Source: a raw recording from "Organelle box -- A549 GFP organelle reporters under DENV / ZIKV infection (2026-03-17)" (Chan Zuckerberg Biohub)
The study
Live A549 human lung adenocarcinoma cells, each well carrying one GFP-tagged marker (NPM1, H2BC21, ACTB, SLC3A2 or G3BP1), were imaged every 6 h on a spinning-disk confocal under four conditions: two uninfected replicate wells, dengue-infected and Zika-infected. The collection allows organelle markers and cell appearance to be compared with and without infection.

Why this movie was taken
It is one of 17 uninfected control fields with this marker (wells A5 and B5), alongside 9 dengue and 9 Zika fields; it was not chosen for what it shows. Two grey panels show the same field. Left: GFP-tagged G3BP1, a marker for stress granules, as a maximum projection that may not span the whole cell depth, gamma 0.7, fixed contrast; the brightest parts can saturate. Right: label-free phase, one plane. No nuclear or membrane channel is shown. 0.353 µm per pixel. Only 5 frames, at 0, 6, 12, 18 and 24 h after the first, so cells can move, divide or detach unseen in between. No virus was added. Bleaching, drift and focus are uncorrected.

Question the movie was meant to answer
In uninfected cells, how is G3BP1-GFP distributed, and do its distribution, the cells' shape or their number change over 24 h?

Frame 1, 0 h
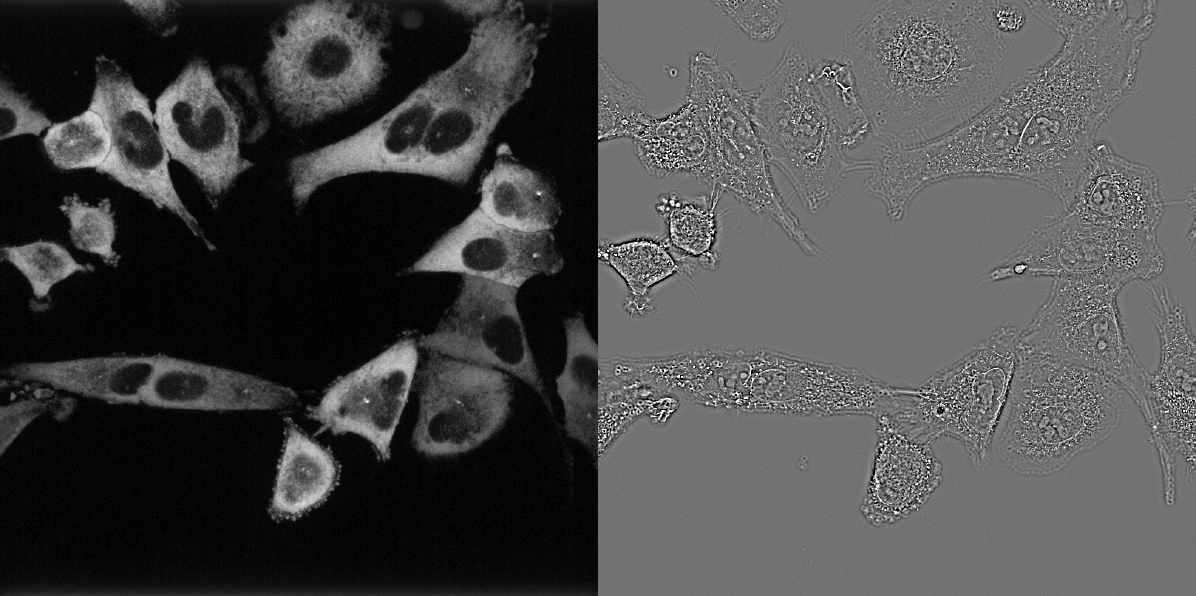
These A549 cells are keeping G3BP1 in its resting, dispersed state: G3BP1-GFP fills the cytoplasm almost evenly and is largely excluded from the nuclei, which stand out as dark ovals. G3BP1 is an RNA-binding protein. Work in other cells shows that when stress stalls translation and mRNAs are released from polysomes, the exposed mRNA binds G3BP1 and the two condense into stress granules (PMC10824102). While mRNAs stay loaded with ribosomes, few such binding sites are free. Dengue and Zika are known to interfere with this response (PMC6613768), so these virus-free cells set the baseline for judging infected wells.

No cell shows the many large cytoplasmic granules of an acute stress response. A few cells carry one or several tiny bright specks, often near the nucleus; these could be small condensates, aggregated tagged protein or vesicle-associated signal, and a single marker cannot tell which.

The culture is sparse, with about 20 cells, most of them spread and drawn into tapered extensions around open substrate. A few are compact with knobbly edges, possibly rounding, poorly attached or still re-spreading; their greater thickness may partly explain their brighter G3BP1 signal and weaker nuclear contrast. One large tapered cell contains paired nuclei, suggesting binucleation or incomplete separation after division. A second pair of nuclei, in what looks like one long spindle, belongs to two abutting cells: the G3BP1 level steps up between the nuclei. Several other nuclei are lobed, as is common in this aneuploid cancer line.

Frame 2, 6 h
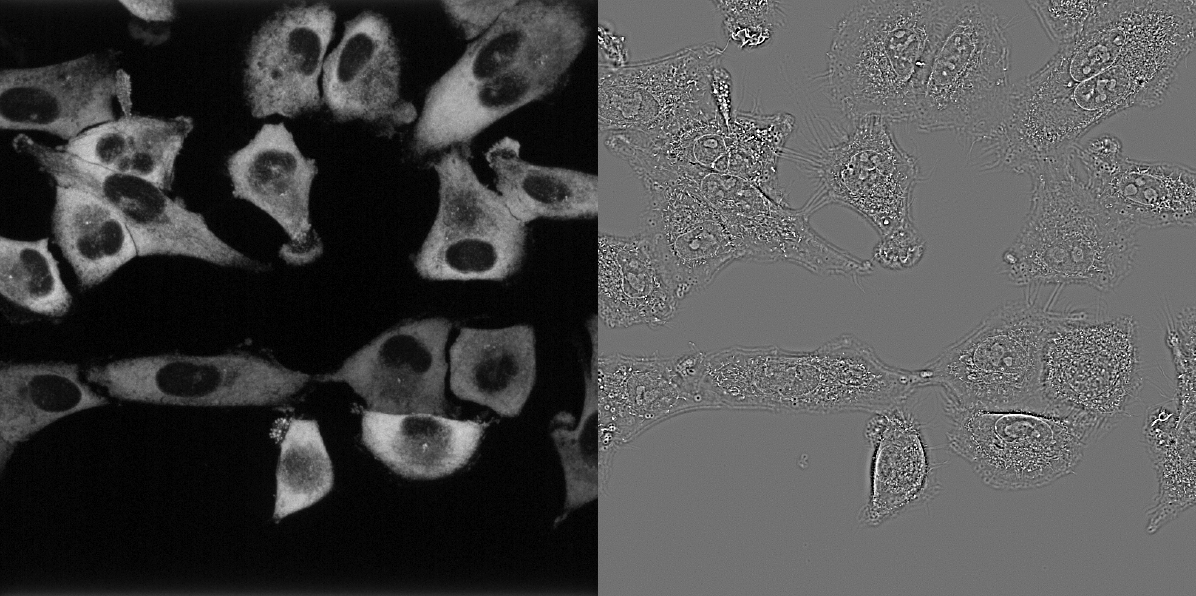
G3BP1 stays dispersed through the cytoplasm and largely excluded from nuclei, so six hours of culture and repositioning have not triggered visible stress-granule assembly. The few tiny specks remain isolated, as expected if most mRNA is still being translated, though translation itself is not measured.

The cells are moving and remodelling their attachments, while their number stays near 20. Spread cells now occupy the area of the two compact, knobbly neighbours seen at the start; if they are the same cells, those were still attaching, or perhaps re-spreading as a pair after division, rather than dying. Fine fibres in phase and a ruffled cap on one cell's narrow end fit adhesion turnover during migration.

Two apposed cells sit where one large cell lay, probably its daughters, but mitosis was not captured and a neighbour could have moved in. The two abutting cells of the elongated row have separated further, now joined only at a narrow, frayed contact. The large tapered cell still has paired nuclei, which supports stable binucleation there. Another cell, in the cluster that was already dense, holds a nucleus split into several separate lobes, a form that may be left by an earlier faulty mitosis.

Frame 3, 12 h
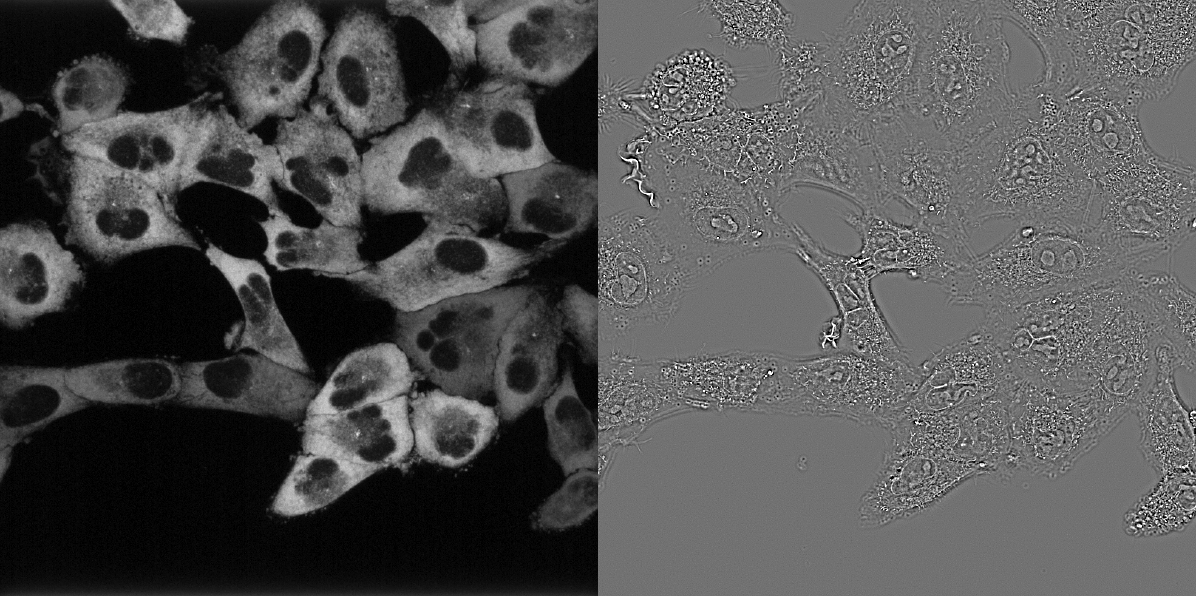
The population has grown and closed up, most likely through divisions plus cells crawling in: roughly 20 cells have become about 30, and many now abut along shared edges. The two strongly G3BP1-positive cells at the lower margin appear replaced by four of similar brightness, as if both divided and passed on their tagged protein. The two small, neighbouring central cells are another possible daughter pair. No mitosis was caught. One cell at the edge of the upper cluster is compact and studded with small surface blebs yet keeps a visible nucleus, so it is not in open mitosis; it may be re-spreading or loosely attached.

Many nuclei are now notched or multilobed. Recent mitotic exit could explain some, but the cell whose nucleus was split into several lobes six hours ago, still recognisable beneath the blebbed cell, keeps the same form, so at least one such nucleus is long-lived. Separate lobes can mimic two nuclei, and the large paired-nucleus cell can no longer be identified with confidence, so its stable binucleation cannot be followed.

G3BP1 remains dispersed and largely excluded from nuclei, so growth and crowding have not provoked visible stress-granule assembly. Several cells hold a few specks beside a nuclear notch, where the centrosome and vesicles often gather. That clustering makes vesicle-associated or aggregated signal more plausible than classical, scattered stress granules, though neither is proven.

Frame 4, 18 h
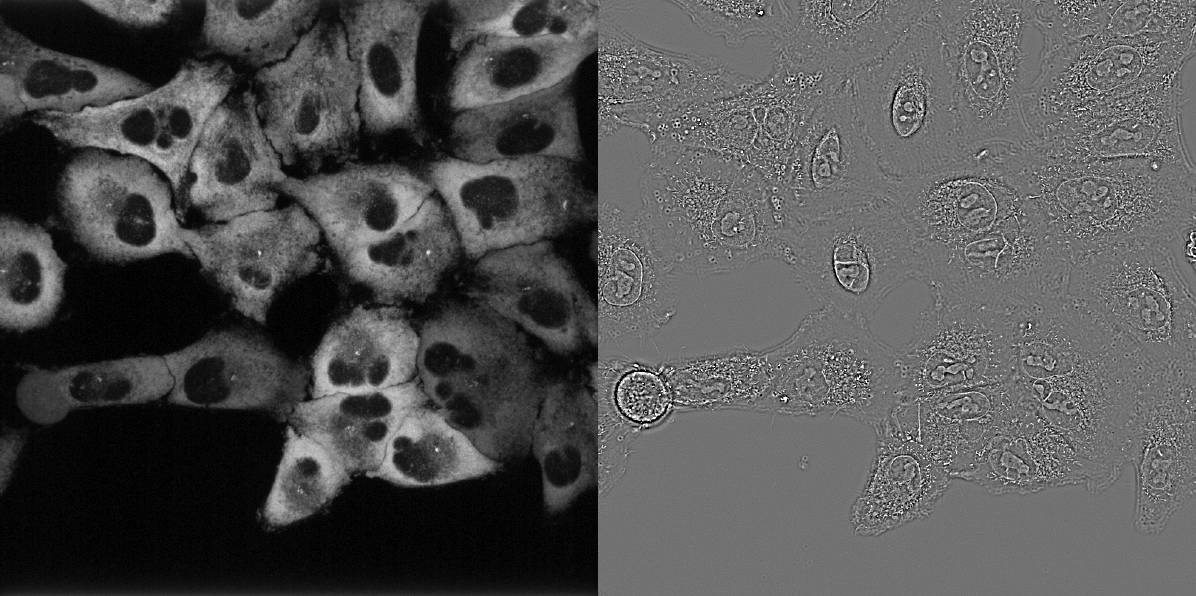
The cells spent this interval flattening and sealing gaps more than multiplying: about 27 are visible, slightly fewer than at 12 h, yet they cover more of the substrate and most are broader. In three of the flattest, phase shows the nucleus as a sharply refractile oval in nearly featureless cytoplasm, as if the nucleus bulges from a very thin cell, although focus could add to this. The two narrow central cells are no longer recognisable; broad cells fill much of their area, consistent with young daughters re-spreading, although identities are uncertain.

One cell at the left end of the elongated row is now spherical, about 20 µm across and sharply refractile in phase, and its G3BP1 signal is uniform with no dark nucleus. That fits mitosis, when the nuclear envelope breaks down and cytoplasmic protein mixes throughout, though no chromosome figure is visible and detachment or death is possible. Its signal is about half that of the adjoining cell, perhaps because the projection samples only part of a tall cell.

The dimmer cell beside the G3BP1-bright group still has separate nuclear lobes after six hours, and the multilobed cell in the upper cluster has kept its lobes since 6 h. Both favour persistent nuclear irregularity over recent mitotic exit.

G3BP1 otherwise stays dispersed and largely outside nuclei. Several cells show one compact speck near the nucleus, unlike a stress-granule response with many scattered granules; probably these are centrosome-region or aggregated signal.

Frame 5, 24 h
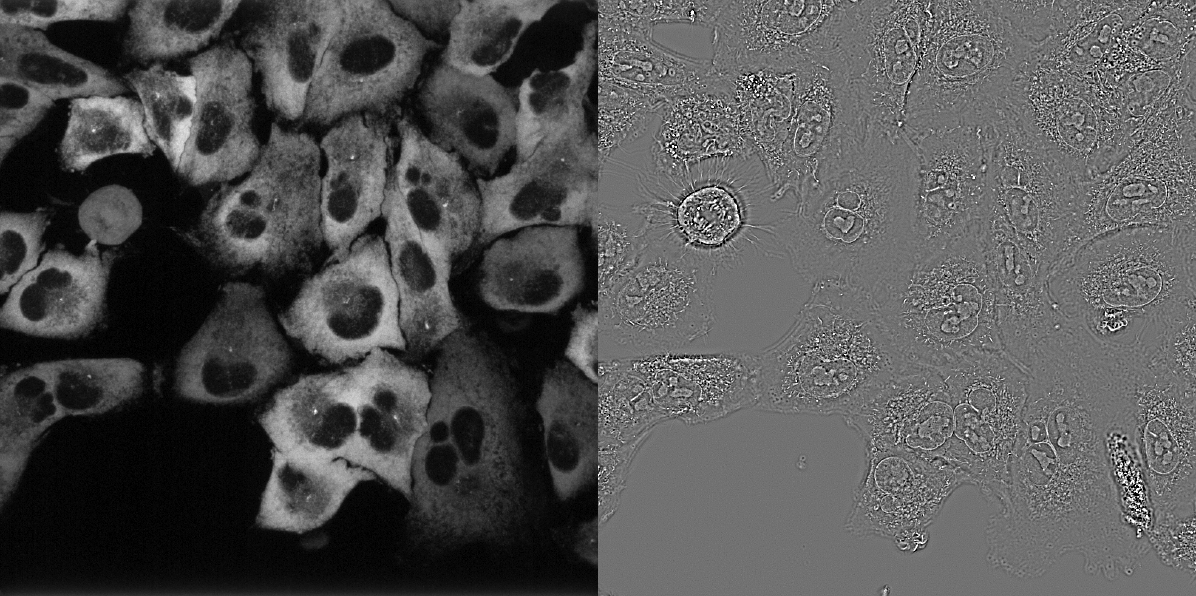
The culture is still proliferating and rearranging without a visible stress-granule response. A second cell has rounded, where a spread cell lay at 18 h beside the open substrate: its G3BP1-GFP is nearly uniform with no nuclear shadow, and phase shows radial fibres still anchoring it. Retraction fibres alone do not prove mitosis, since interphase cells rounding during detachment leave them too (PMC10165398). The loss of the nuclear shadow, with only small darker patches near the cell centre that could be condensed chromosomes excluding G3BP1, makes mitosis the better reading, though division was not captured. The earlier sphere is gone, and I cannot tell its daughters from incoming cells.

Cells are also exchanging neighbours. Two joined members of the elongated row have separated, leaving faint material between them, and the G3BP1-bright cells have shifted. Two bright nuclei-bearing bodies, each with its own juxtanuclear speck, now show no boundary between them, where thin dark lines separated the bright cells at 18 h; they may be overlapping, a binucleate cell or fused cells. Their dimmer neighbour keeps separate nuclear lobes while spreading a broad margin, again supporting stable nuclear irregularity. The rough, refractile bodies lacking strong G3BP1 may be dead-cell debris.

Over 24 h, cell number rose from about 20 to just over 30, while G3BP1 stayed cytoplasmic and dispersed, with nuclear exclusion clearly lost only in the two rounded cells. Specks persist singly or in pairs, often in nuclear notches, which fits centrosome-region, vesicle-associated or aggregated signal.

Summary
G3BP1 is an RNA-binding protein that, in other cells, condenses with mRNA into stress granules when translation stalls. In these cells it stayed in its resting state, dispersed through the cytoplasm and mostly excluded from nuclei, while the population grew and rearranged. At 0 h the culture was sparse, with tapered cells around open substrate. By 6 h cells had shifted and remade attachments. By 12 h about 20 cells had become about 30, and many abutted. At 18 h, with about 27 visible, cells were mostly broader and gaps narrower; at 24 h just over 30 were visible. One sphere at 18 h and another, with retraction fibres, at 24 h had no clear nuclear shadow, as expected if mitosis opened the nuclear envelope and let cytoplasmic protein mix in. The 24 h sphere is the stronger case, with small darker central patches that could be chromosomes; detachment remains possible for the first. Compact cells at 0 h also had weak nuclear contrast, probably from thickness. No division was caught.

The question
The movie answers this partly. All five frames show clearly that G3BP1-GFP stays cytoplasmic and dispersed, with only isolated specks and no widespread stress granules; the rounded cells at 18 and 24 h are the main exception to nuclear exclusion. The imaging could have shown many granules: strong specks stayed at roughly 10 to 18 per frame here, whereas a Zika field imaged the same way has hundreds of bright spots by 24 h, whatever their identity. Granules that formed and dissolved between frames would be missed. Cell shape changed from sparse and tapered (0 and 6 h) to broader and more packed (12 to 24 h). Visible number rose from about 20 to just over 30, mainly between 6 and 12 h, but division and migration across the field edge cannot be separated. One field also cannot represent the whole control or show what infection changes.

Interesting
1. Multilobed nuclei seem more frequent from 12 h onward, but they are also present earlier and in other uninfected fields from the start. One cell keeps several lobes from 6 to 18 h, and the dim cell beside the bright group keeps separate lobes from 12 to 24 h. This could reflect chromosome missegregation, fused or multiple nuclei, or imaging stress. Persistence is fairly secure if each is one cell; the cause is uncertain. Label DNA and lamin, image every few minutes, and compare with unimaged wells.

2. Compact specks sit singly or in small numbers beside nuclei, often in notches. They may be aggregated tag, vesicle-associated signal or a centrosome-region condensate; I favour none strongly. Co-stain pericentrin, lysosomes, poly(A) RNA and endogenous G3BP1 in untagged cells. Cycloheximide should dissolve true stress granules.

3. G3BP1-GFP level differs between neighbours, and the bright cells at the lower margin stay grouped, suggesting inherited expression. At 24 h two of them show no boundary, so overlap, binucleation or fusion also needs excluding. Confidence is moderate because thickness and projection affect brightness. Track lineages with a volume marker, then test whether bright cells form granules more readily under arsenite.

